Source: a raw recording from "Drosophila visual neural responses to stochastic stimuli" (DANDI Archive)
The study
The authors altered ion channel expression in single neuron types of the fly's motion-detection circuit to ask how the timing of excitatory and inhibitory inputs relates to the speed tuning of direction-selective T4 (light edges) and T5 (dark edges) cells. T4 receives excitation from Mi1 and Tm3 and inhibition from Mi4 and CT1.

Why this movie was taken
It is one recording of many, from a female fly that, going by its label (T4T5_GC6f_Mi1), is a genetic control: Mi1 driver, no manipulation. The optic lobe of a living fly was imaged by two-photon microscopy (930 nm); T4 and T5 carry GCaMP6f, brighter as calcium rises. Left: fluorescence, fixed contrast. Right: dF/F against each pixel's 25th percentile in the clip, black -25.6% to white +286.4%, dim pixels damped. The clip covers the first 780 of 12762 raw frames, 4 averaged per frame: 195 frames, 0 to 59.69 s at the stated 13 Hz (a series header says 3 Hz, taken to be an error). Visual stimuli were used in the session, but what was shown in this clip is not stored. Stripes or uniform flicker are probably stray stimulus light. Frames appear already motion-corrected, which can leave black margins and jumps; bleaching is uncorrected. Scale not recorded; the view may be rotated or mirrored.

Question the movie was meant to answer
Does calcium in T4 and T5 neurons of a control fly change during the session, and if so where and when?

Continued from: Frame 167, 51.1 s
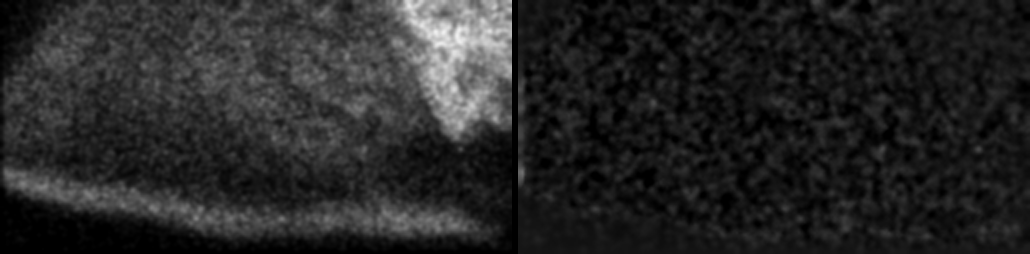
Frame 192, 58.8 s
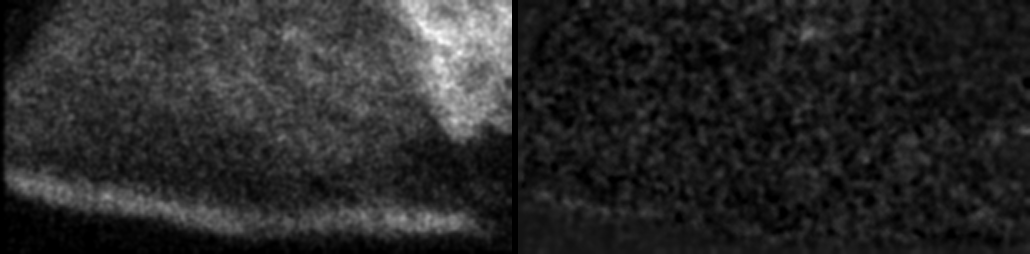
The T4/T5 population stays near resting calcium for almost the whole interval, so the lull noted at 51.1 s continues. The background light is low and flat until about 56 s, so the quiet falls in a period with little overall change on the display. The one candidate response comes late: by 57.5 s a small patch brightens deep in the neuropil, far from the border band, peaks at about 58.2 s as two or three bouton-like puncta, and persists as a weaker spot at 58.8 s, with a slight local rise in fluorescence too. The same site carried the faint deeper patch from 10.2 s, just ahead of the strongest episode, and the light has begun to rise again now as it had then. A few terminals are probably receiving weak input there, though no active dendrites accompany them.

Faint lines along the border band and the edge of the bright mass follow anatomical boundaries and come and go, so slight tissue movement explains them better than calcium entry.

With indicator and arbors still present, the long quiet supports calcium rising in brief, local episodes, the strongest of them when light is increasing. Spontaneous firing is not excluded for the small ones.

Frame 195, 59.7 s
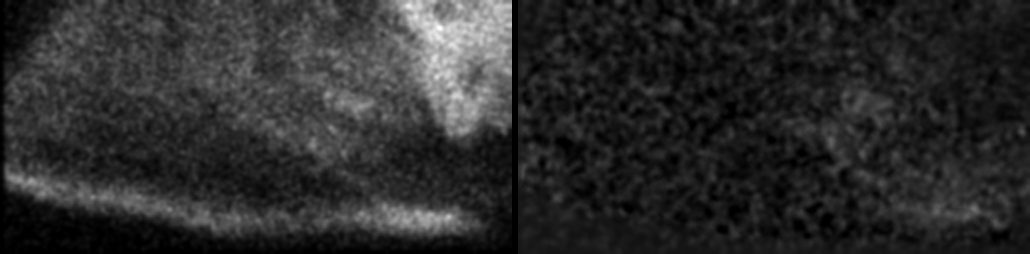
The long lull is probably ending, as T4/T5 arbors at the far end of the border band begin to gain calcium again. The weak deep spot at 58.8 s is gone by 59.1 s, so it marked at most a brief input. By 59.4 s the band's far end is slightly brighter. At 59.7 s it strengthens, along with a compact patch in the neuropil near the bright mass and a faint oblique streak along the neuropil's band-facing edge, while the rest of the band stays near rest.

Band end and this neuropil site were also active together at 11.4 to 11.7 s and at 34.8 s, so a third pairing strengthens the case for retinotopically matched dendrites and terminals, though no continuous bundle is visible. The background light is rising again, about 25 s after its previous rise, itself about 23 s after the first, and band and terminals became active during both. Recurring visual drive therefore looks likelier than spontaneous firing. The rise is weak and partly diffuse, with haze also outside the arbors at 59.4 s, so a small focus shift or the stray light could contribute. The clip ends before a peak or spread can be seen.

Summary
T4 and T5 dendrites compare excitation and inhibition from neighbouring points in space. In other work, their axons carry the direction-selective result to the lobula plate, sorted by preferred direction [PMC6361130]. Here the border band is probably a dendritic layer and the broad neuropil probably lobula plate.

Calcium rose in brief, local episodes above a mostly quiet population. Weak signals faded by 2.8 s. Two band foci and facing neuropil were active from 3.4 to about 8 s. The strongest episode began at 9.2 s, when the band's far end, an oblique neurite bundle and terminals loaded together (10.5 s). From 11.1 s activity travelled along about a third of the visible band in 1.2 s, stalled by 12.6 s, while terminals moved away from the band until they left the view at 14.5 s. Weaker events followed at 16.3, 20.3, 23 to 24 and 28 s. From 32.9 to 35.1 s activity travelled in the opposite direction through terminals and band, then separate band foci lasted until 38.2 s. After a small event at 41.5 to 42.8 s the cells stayed near rest until a weak deep patch at 57.5 s and a rise at the band's far end at 59.4 to 59.7 s.

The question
Yes: calcium in this control fly's T4/T5 neurons changes, locally and repeatedly. The 10.5 s frame shows band, bundle and terminals active together. The 12.6 s frame shows activity in new band and neuropil positions, and 34.8 s shows the end of the reversed run. The quiet from 43.4 to about 57 s gives the contrast. Anatomy stays largely in place, so movement or stray light cannot explain the main events.

The timing also points to the drive. Faint light outside the tissue, probably leaking from the display, rises at about 9 to 14 s, 32 to 38 s and from 57 s, and falls at 21 to 27 s and 44 to 49 s. Both travelling responses fall in the first two rises. Four other control flies show much the same light cycle, with surges of calcium near 10 to 13 s and 34 to 36 s. Slowly moving bright edges, which T4 prefers in other work [PMC5582866], are therefore the likeliest cause of the main events, and the band is probably T4's medulla layer. The 3.4 to 8 s episode has no matching light change and stays unexplained.

The movie answers whether and when clearly, but where only partly, because T4, T5 and the lobula plate layers cannot be told apart. Without the stimulus record it cannot measure direction selectivity or speed tuning.

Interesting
1. Activity crossed band and terminals in one direction at 11.1 to 14.5 s and in the opposite direction at 32.9 to 35.1 s. The two terminal trails lie side by side. I am confident that both progressions occurred, moderately confident that edges moving in different directions caused them, and less sure that the trails are different lobula plate layers. Bright edges in four known directions, plus a layer marker, would test it.

2. A second, deeper neuropil patch brightened at 12.0 s and moved away from the band alongside the main terminals until about 13.2 s. It could be another lobula plate layer sharing retinotopic input. Confidence is low to moderate, because no layers are resolved. The same edges and marker would test it.

3. Terminals sometimes responded without visible dendritic activity (13.5 s, 27.7 s), and band foci without clear terminals (22.5 s, 36.9 s). Out-of-plane arbors or mixed T4 and T5 axons are the likeliest reasons; true compartment differences are possible but uncertain. Fast volumetric imaging of sparsely labelled T4 or T5 cells would separate these.

